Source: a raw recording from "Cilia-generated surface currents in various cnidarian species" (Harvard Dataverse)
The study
Live cnidarians of many groups, including corals, anemones, octocorals, hydrozoans and jellyfish, were filmed after a concentrated suspension of fluorescent beads was applied, to trace any water movement along the body surface. There are usually three specimens or colonies per species, with no recorded treatments or controls.

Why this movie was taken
It is one recording of that survey, showing live Ectopleura crocea, a hydroid with tentacled polyps on stalks, from a video of specimens #1-3; which specimen is in view is not stated. Beads (63-75 µm) appear as bright dots or clumps, and as discs when out of focus; glow enlarges them. Cilia are not labelled and no tissue stain is recorded; tints depend on the lighting. Magnified colour video under red fluorescence lighting, single view, orientation and µm/pixel unknown. The excerpt covers 145.0 to 174.9 s of a 201 s video, the second of two fields: 300 frames, 0.1001 s apart (one in 3 kept), shrunk 4.50x. When beads were added is not recorded. Beads can also move by sinking, leftover flow or the animal's own movements, and can stick in mucus; whole-view shifts and focus or brightness changes can come from the camera or operator.

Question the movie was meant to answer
Do beads near the animal's surface move in any consistent way relative to it, and if so where and in which direction?

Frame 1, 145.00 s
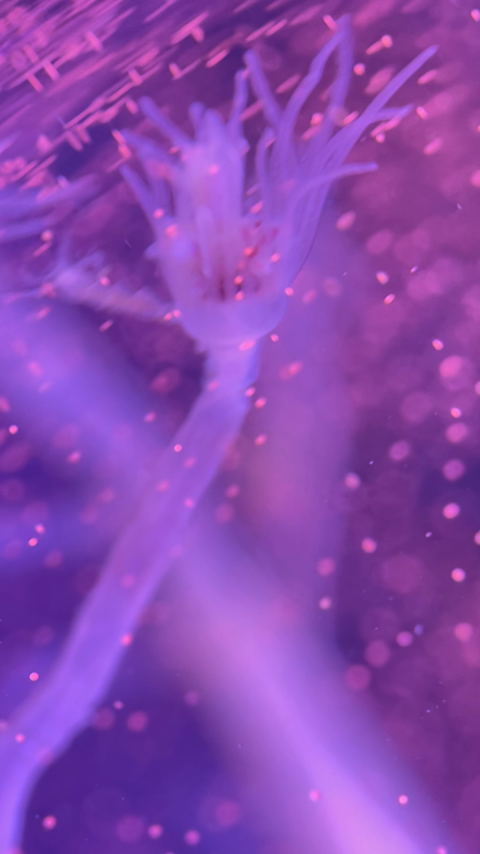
This is a polyp of the colonial hydroid *Ectopleura crocea*. A slender stalk, normally sheathed in perisarc, carries a naked hydranth whose outer whorl of long aboral tentacles surrounds a central body, with a shorter oral whorl around the mouth at its tip [PMC3386928]. In this genus, tentacles armed with stinging cells catch passing prey and pass it to the mouth, and reproductive gonophores hang between the whorls. The reddish structures deep in the crown are probably gonophores or pigmented gut tissue, but the focus is too soft to decide. Out-of-focus stalks and a neighbour's blurred tentacles suggest a cluster. A small slender body projects from beside the crown base, with a row of short projections along one side and thin processes at its free end; it may be a young polyp or a clinging animal such as an amphipod.

The beads test whether the surface drives its own water flow, perhaps by cilia, or whether the polyp simply feeds from ambient currents. Drive by the animal would appear as consistent bead travel hugging the tissue.

Here the hydranth is open, its tentacles extended and swept up into a cup rather than contracted. Beads beyond the tentacle tips look like long streaks, but streaks in one region point in two crossing directions, so off-axis optics probably stretch them and they are not evidence of fast flow. Beads overlying the crown base may be stuck or merely in front.

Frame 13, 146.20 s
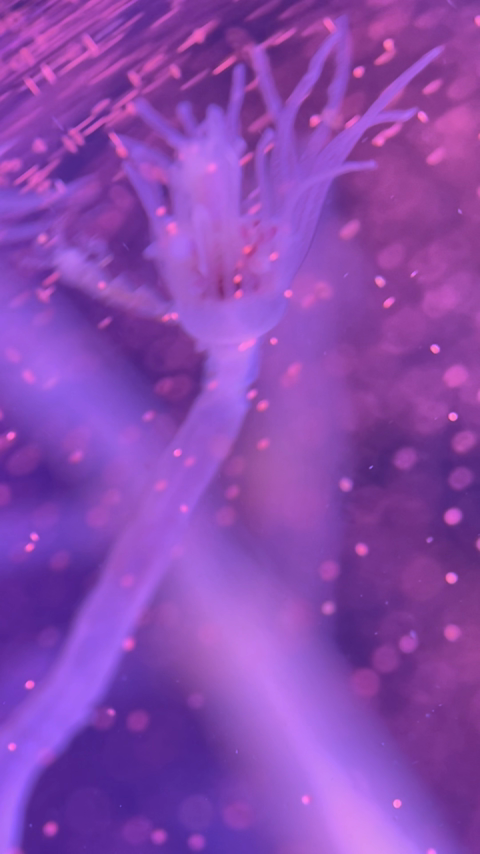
The hydranth holds its open feeding posture, with only slight sway at a few outer tentacle tips and no contraction or swallowing. Beads over the crown base and on one outer tentacle keep their places relative to the tissue, so they are probably held there, by mucus or simply by lodging among the tentacles. The slender side body already moves: its free end lifts while its attached end stays at the crown base, and most nearby sharp beads sink, so it probably lifts itself.

Beads around the stalk creep slowly past it. Most shift a little toward the stalk's lower end, but sharply focused ones mainly slide one way across it while most blurrier ones slide the other. A shared descent with depth-dependent sideways drift suggests settling plus weak leftover circulation. Beads close to the stalk move no faster than distant ones, so nothing here points to ciliary transport, though 1.2 s is short.

The streaked beads beyond the crown also only creep, down and sideways across their own long axes, far too slowly for their length to be motion blur.

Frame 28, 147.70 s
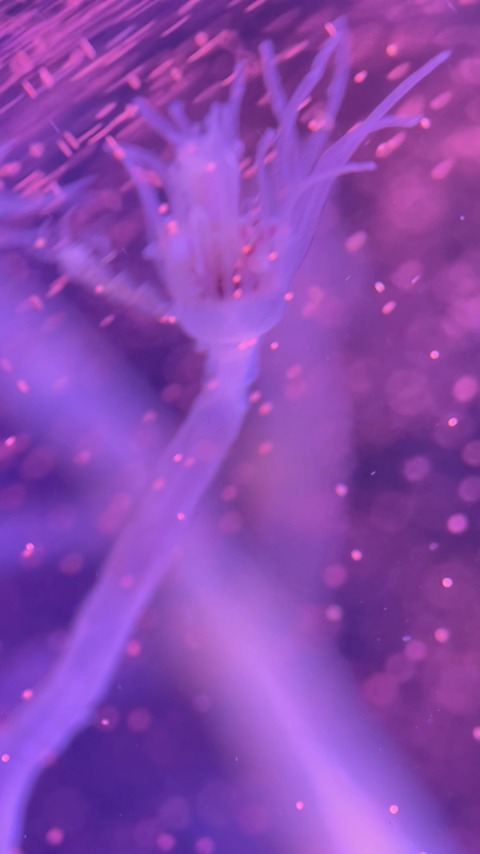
The hydranth is still holding its open feeding posture. A couple of outer tentacles sway slightly, and the bead at one tip moves with its tentacle, so it is probably stuck there. The beads over the crown base again keep their places, with no sign of passage toward the mouth.

Beads over the stalk now separate into two groups: a few stay fixed against the tissue, so they are probably adhering to the perisarc, while others slip past toward the stalk's lower end. The drifting beads keep the same depth-dependent split, and many blurrier ones well away from the animal travel farther than those beside the neck and crown. Ciliary pumping should make motion strongest against the tissue, so this still favours settling in leftover circulation, although a weak surface current could be masked. The streaked beads beyond the crown keep creeping down and sideways no faster than these, so the open tentacles are not standing in a fast stream either.

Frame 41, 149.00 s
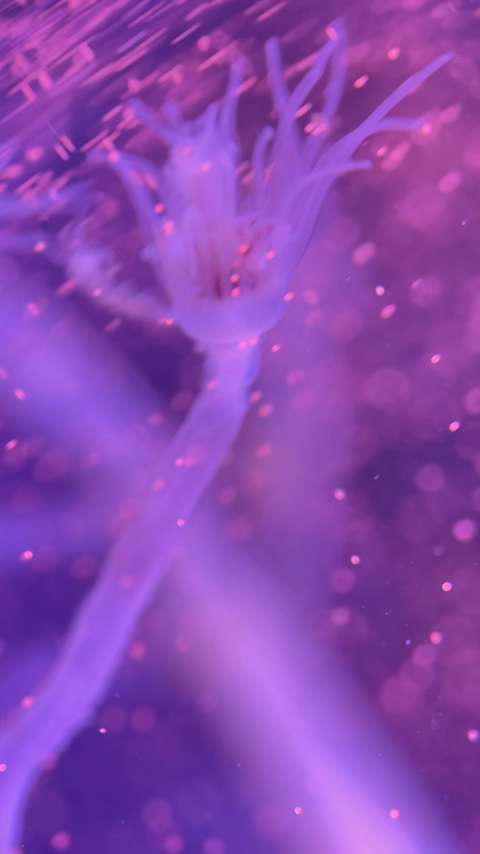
The hydranth begins to lean. Its pale central column, probably the oral end although a bundle of near-side tentacles is possible, tilts toward the side structure, and the reddish tissue deep in the crown follows by a smaller amount, while the crown rim and neck stay put. Movement that grows with distance from a fixed base fits bending of the hydranth better than a camera shift.

The side structure moves independently. Its pale free end swings toward the hydranth, then dips over the last few tenths of a second. That fits muscular bending, though a local eddy could nudge something so slender. It may be a young polyp or a clinging animal; blur prevents a choice. The nearest outer tentacle also curls outward and downward. Beads seen against its tip shift less than the tip, so some probably lie in front or behind, or are only loosely held. The open hydranth does not move its trapped beads toward the mouth.

Free beads continue down past the stalk. The opposing sideways slide of the sharp beads is fading, with several now drifting the same way as the blurrier ones, so the circulation itself is changing. Settling in weak circulation still explains the drift better than ciliary transport.

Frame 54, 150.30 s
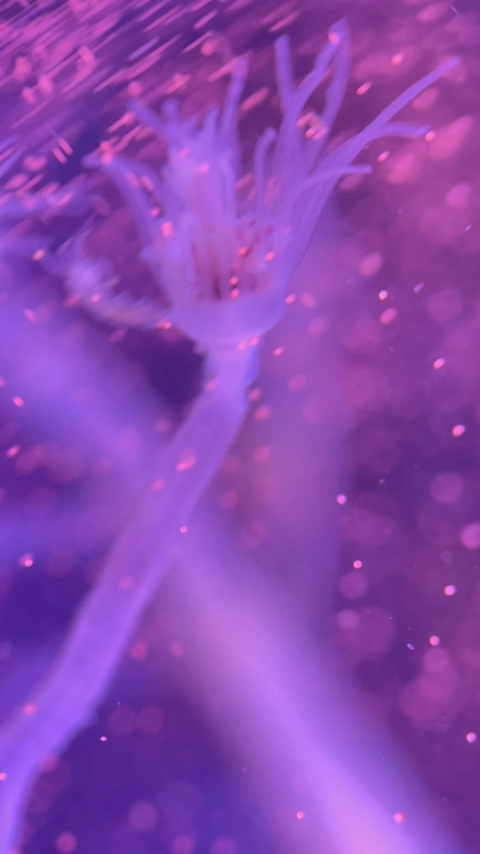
The hydranth still feeds open, and its crown spreads slightly. The long tentacles farthest from the small side structure lean outward and downward at their tips, while the one nearest that structure leans the opposite way. The crown base and neck stay fixed, so this is not a whole-view shift. Slow relaxation or active bending of the tentacle muscles could produce it. However, free beads near the leaning tips travel a similar distance in a similar direction, so weak flow could also be pushing the flexible ends. The bead that stays at one tip is therefore weaker evidence of sticking than I suggested, since drifting alongside would look similar here.

The side structure sags farther, mostly early, then nearly holds, without contracting sharply.

The sharp beads have now reversed their sideways drift: most slide away from the side structure's side, the same way as the blurrier ones, while still sinking. The animal's surface did nothing to match that switch, so a change in the surrounding circulation is the simplest cause. Beads over the crown base remain lodged and do not approach the mouth, and some blurrier beads well away from the stalk travel farthest, which again gives no sign of a ciliary current hugging the tissue.

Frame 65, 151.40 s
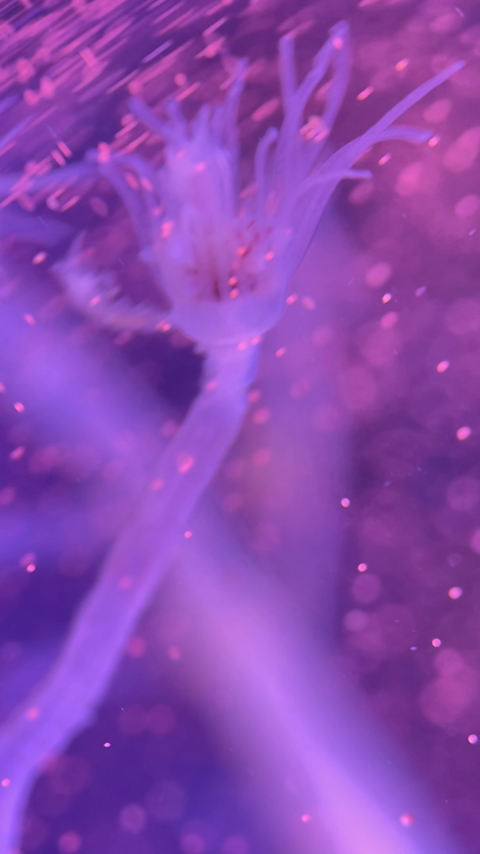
A slender process beside the crown lifts over the first half second, then nearly holds. It begins as a blurred band below the tip of the outer tentacle nearest the side structure, and ends in line with that tip, looking almost continuous with it. It could be a neighbouring polyp's tentacle swinging up, or this tentacle's own outer part coming into view. Active bending is likely, because nearby beads, including the one at the tentacle tip, do not make the same upward sweep. A local eddy remains possible, and the blur cannot show whether the two really touch.

The side structure sags slightly again, and the far tentacles lean out a little more. The hydranth stays open, and its lodged beads do not approach the mouth. Some beads over the stalk stay put while another slides past. In the open water opposite the side structure, blurrier beads still drift farther outward than sharp ones, so no ciliary current along the surface is evident.

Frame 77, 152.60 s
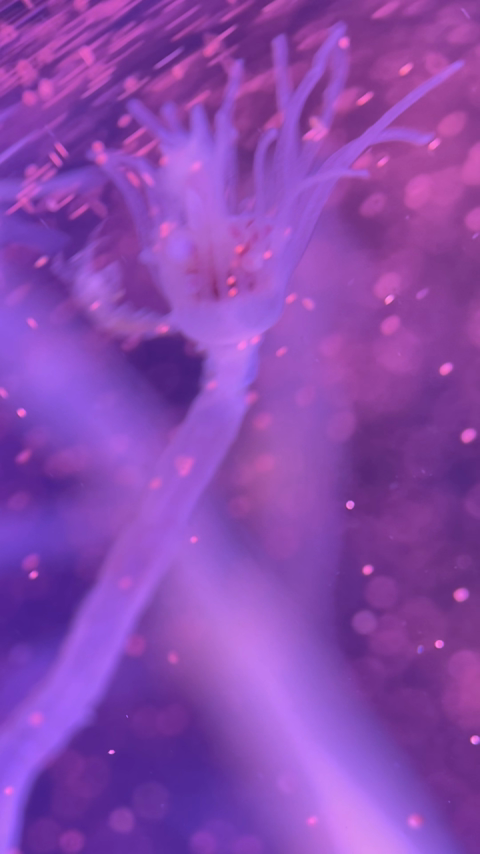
The hydranth keeps feeding open and shifts only its more flexible parts. Two upright tentacles in the middle of the crown lean gradually toward the side structure, while the bead overlying a neighbouring tentacle's tip slips the other way until it sits at that tip's edge. Tentacle and bead movements that oppose each other make slow muscular bending likelier than a shared push from the water, though flow may differ with depth. They also suggest this bead is drifting in front or behind, or only loosely held.

The side structure reverses its earlier sag: its pale end swings back toward the crown and looks more upright, most clearly in the second half. The fixed crown base rules out a view shift, and bending in both directions fits active movement, though an eddy remains possible.

Lodged beads make no progress toward the mouth. Several beads on the mid-stalk hardly move, while free beads creep past and a blurred one in open water travels farthest, so there is still no sign of surface-driven transport.

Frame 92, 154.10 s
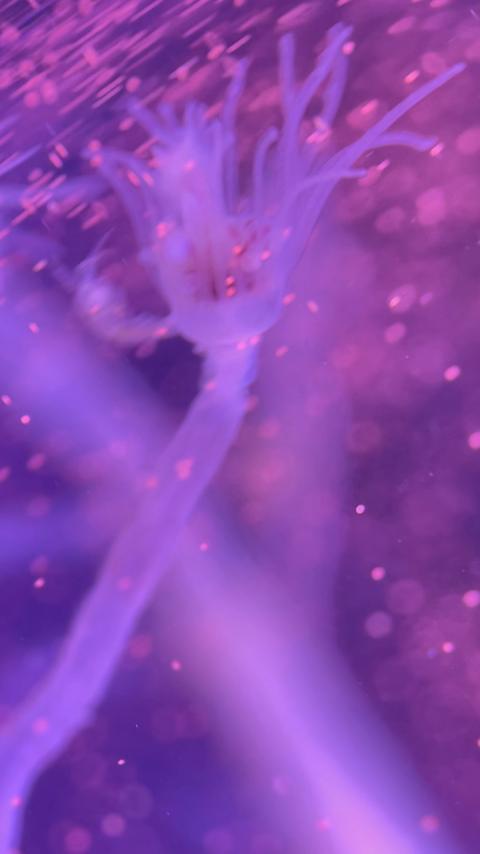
The hydranth stays open, and its tentacles keep making small adjustments. The upright tentacles that had leaned toward the side structure now lean back away from it, while the crown base holds still. The reversal suits alternating muscular bending, although nearby free beads drift roughly the same way, so water could be helping. The side structure's pale tip continues rising slightly toward the crown.

On the far side, a soft-focus bead drifts down until it overlaps the tip of a short, outstretched tentacle. The tip barely moves and shows no recoil or curl toward the mouth. In other hydrozoans, food chemicals help trigger capture, so inert beads may be ignored, but this one may simply lie in front or behind.

Two mid-stalk beads still hold their places, while those over the lower stalk slide down and sideways like sharp beads in open water. They are probably drifting in front of it. A blurred bead away from the animal again travels farthest, so no surface-driven current is apparent.

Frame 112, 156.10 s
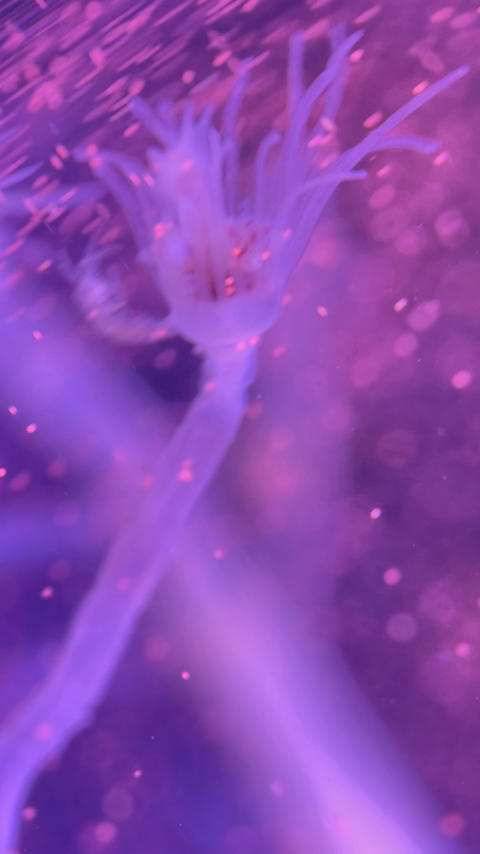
The soft-focus bead that overlapped the short outer tentacle's tip has now drifted past it, down and outward. The tip neither followed the bead nor flinched, so the bead was probably passing in front or behind rather than being held or ignored by the tentacle. The hydranth stays open, and beads lodged over the crown base make no progress toward the mouth.

The tall upright tentacles keep leaning gradually away from the side structure while the crown base nearly holds still. Nearby free beads shift a similar way, so weak flow bending the flexible tips explains this about as well as muscle action.

Sharp and most blurred beads continue the shared sideways drift that set in by about 150 s, and the sharp ones now move somewhat farther sideways than down, although a blurred one near the stalk's lower end still goes the other way. Settling alone cannot do this, so circulation matters more here. Several mid-stalk beads stay nearly fixed, and some blurred ones in open water travel farthest, which still gives no sign of surface-driven transport.

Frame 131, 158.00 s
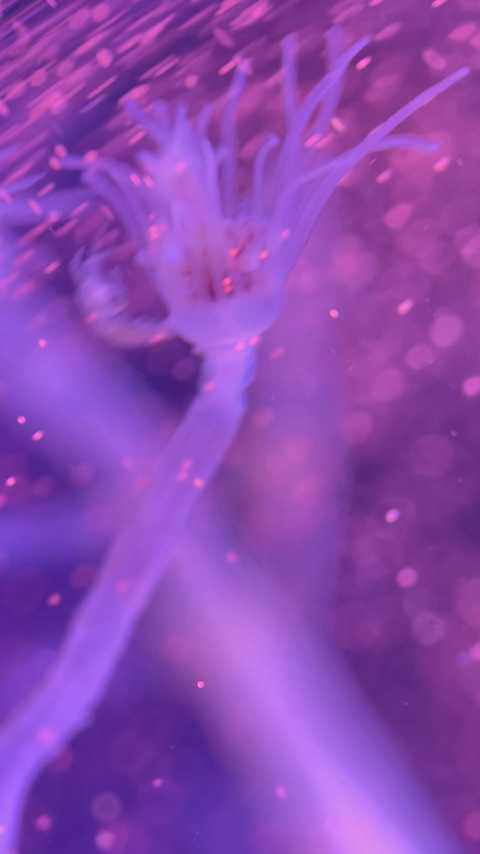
The hydranth is adjusting individual tentacles, and this interval gives better evidence of muscular bending. The short, outstretched tentacle opposite the side structure lifts toward the crown, mostly between 156.4 and 157.0 s, until its tip overlaps the longer tentacle beside it. Free beads just outside it creep slightly downward, so the water there is not obviously pushing it up. Two tall upright tentacles also spread apart at their tips, which a shared push would not readily produce, though flow at different depths could contribute. The hydranth's central column leans farther toward the side structure, against the drift of the free beads, so this lean is probably active too. The side structure's tip rises a little farther, while lodged beads still make no clear progress toward the mouth.

A bright mid-stalk bead separates from its neighbours and slides sideways and down, much as sharp beads in open water do. It was probably drifting in front, while those left behind may be adhering. Some blurred beads away from the stalk still travel farthest, so no surface-driven current is evident.

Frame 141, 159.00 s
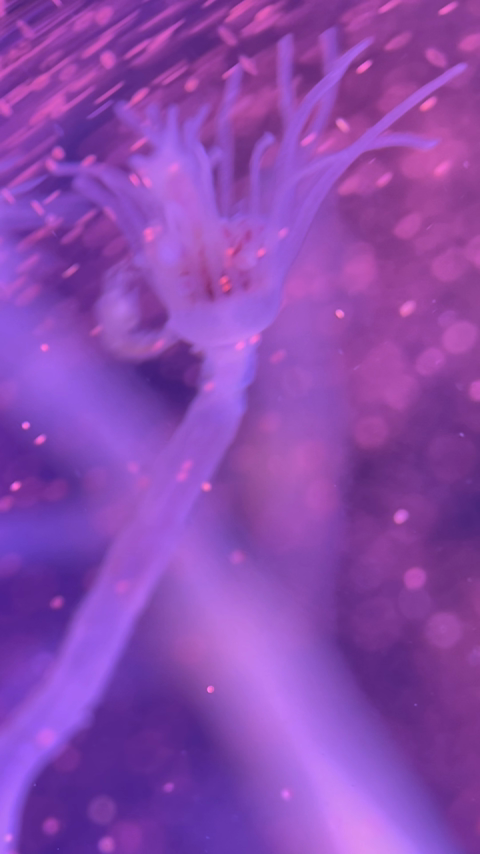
The side structure now makes one of its clearest movements: it curls into a tighter hook, its tip swinging steadily inward and downward toward the crown base over the whole second. Tightening along a bend suggests muscle on its inner side shortening, although one bead just outside it drifts inward nearly as far, so local flow may help. Fine projections at its tip rule against a smooth gonophore; a small tentacled polyp or a clinging animal such as an amphipod fits better.

The hydranth leans toward it at the same time. Its central column tilts as far in this one second as in some earlier two-second intervals, while the rim and neck barely shift. The lean runs against the sideways drift of the free beads, so the hydranth's own bending, or a tug from the side structure, is likelier than water. Several upright tentacles lean slightly the same way. The crown stays open, and lodged beads make no clear progress toward the mouth.

The bright mid-stalk bead slides on to the stalk's edge while its neighbours stay, confirming that it is free. Blurred beads in open water still travel farthest, so no surface-driven current is evident.

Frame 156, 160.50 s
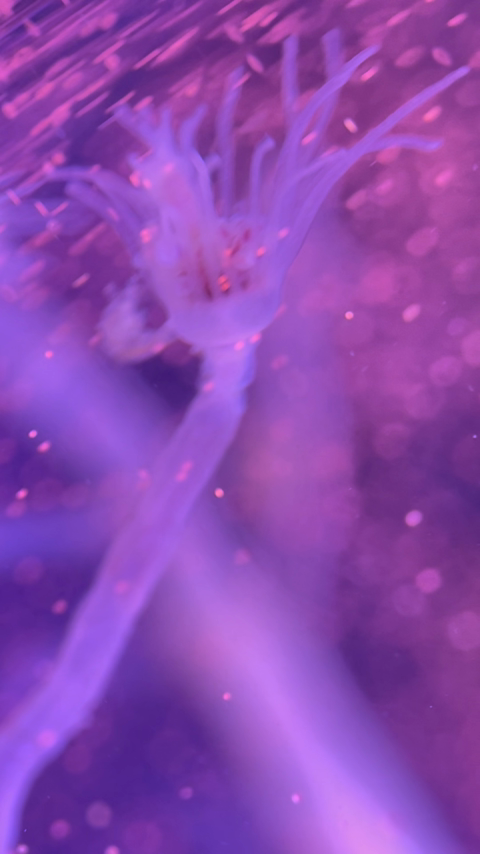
The side structure folds lower beside the crown base, and fine projections at its tip become clearer and fan apart, mostly from about 159.5 to 160.0 s, then hold. A nearby free bead also drifts inward and down, so flow may contribute to the lowering, but it would not readily splay the projections. Active movement is therefore likelier: probably a small polyp spreading its tentacles, or a clinging amphipod moving its limbs. A smooth gonophore now fits poorly, although simple rotation could also have exposed the projections.

The tall upright tentacles lean away from the side structure again. Neighbouring free beads drift the same way, so passive bending explains this as well as muscle does. Lodged beads still do not approach the mouth.

The bright bead has cleared the stalk into open water, while others over the stalk stay fixed, probably adhering. Sideways drift now dominates on the far side of the stalk, and the largest shift is in a blurred bead well away from tissue, which still favours circulation over surface-driven transport.

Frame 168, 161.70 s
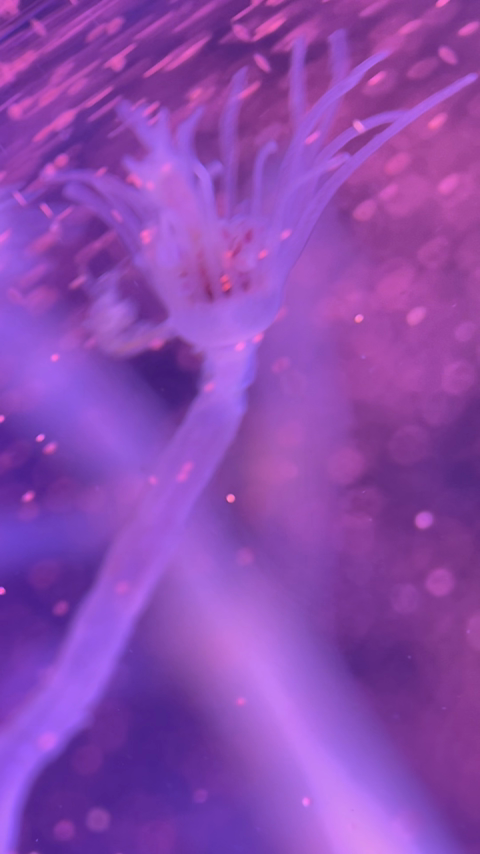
The hydranth flicks a single outer tentacle toward its crown, the clearest sign yet of muscle action in the crown. This is not the short tentacle that lifted earlier but the longer curved one beyond it, opposite the side structure. It sways little until 160.9 s, then sweeps up within about 0.4 s, so that its outer part lines up with the long tentacle beside it, and holds. Nearby beads creep slightly down and outward throughout, so flow did not lift it. In hydrozoans, longitudinal muscle fibres in tentacle epithelial cells can shorten on one side, which probably bends it here. A bead overlapping its new bend is not carried along, so no capture is evident.

The hydranth's lean pauses, and its column eases back very slightly. The side structure partly uncurls away from the crown base, against the drift of nearby beads, supporting active movement by a polyp or clinging animal. The tall tentacles lean with the beads, so flow may be bending those.

Sharp and many blurred beads drift sideways together past the stalk, while a few over it stay fixed, still favouring circulation over surface-driven transport.

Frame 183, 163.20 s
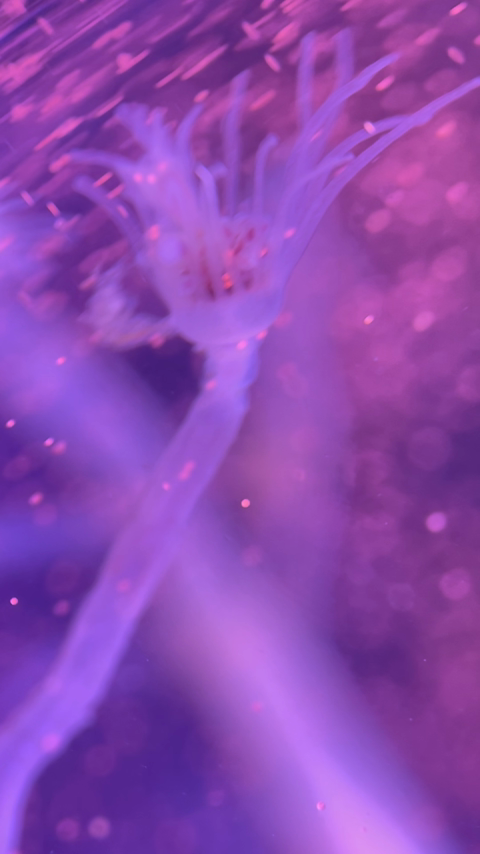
The hydranth now lifts two neighbouring outer tentacles on the side-structure side. Both barely move until 162.0 s, rise toward the crown by about 162.4 to 162.7 s, then hold. Nearby free beads drift inward too, so flow could help with that part, but they sink slightly rather than rise, and a steady drift would not readily give this brief step. As with the earlier flick on the opposite side, one-sided muscle shortening is likelier. Neither tentacle visibly carries a bead inward, and the lodged beads do not clearly approach the mouth.

The crown base, column and neck also swing slightly away from the side structure together, while the lower stalk does not make the same step, so the polyp is partly straightening at its neck rather than the view shifting. This goes with the bead drift, so flow could assist. The curved tentacle flicked earlier stays raised. The side structure spreads slightly outward again, against the drift, while the long tentacles lean with it, so flow may be bending those.

The pattern of blurred beads travelling farthest no longer holds: a sharp bead just off the stalk moves about as far as those in open water. Its path crosses the stalk rather than following its surface, and adhering beads stay still, so broad circulation still fits better than ciliary transport.

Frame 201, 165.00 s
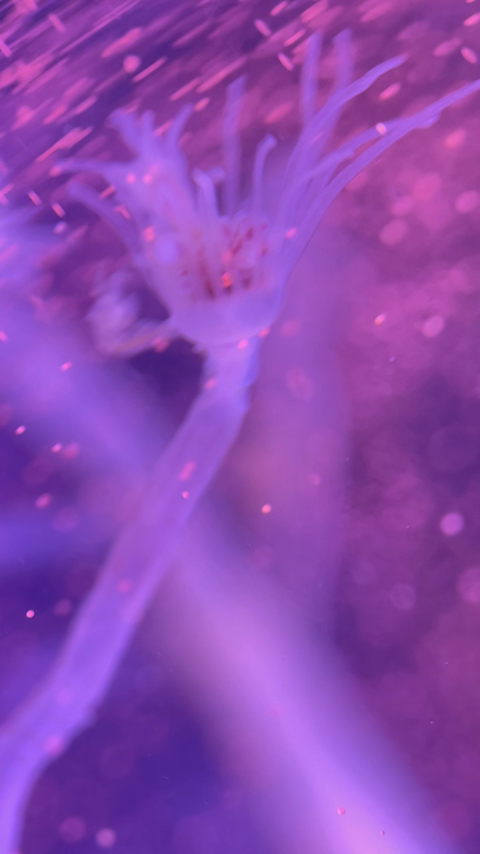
The hydranth loosens the outer tentacles it had just lifted. The two on the side-structure side sink slowly outward over the whole interval, and the tentacle tips above them also lean outward, while the crown base and neck hold still. Nearby free beads drift inward and slightly down, so sinking water could contribute to the lowering but not to the outward spread. Gradual muscle relaxation after the earlier brisk lift is likelier. Across the crown, the long tentacles lean outward with the drift, so flow may be bending those.

The side structure closes into a hook again, mostly by about 164.1 s, opening a clear gap beside the crown. This repeated curling supports active movement, though it still does not separate a small polyp from a clinging animal.

Lodged beads make no progress toward the mouth. A small bead crosses the mid-stalk obliquely while its neighbour stays fixed, and sharp beads beside the stalk now travel at least as far as blurred ones. Because they drift the same way on both sides, cutting across the stalk, circulation still explains this better than ciliary transport.

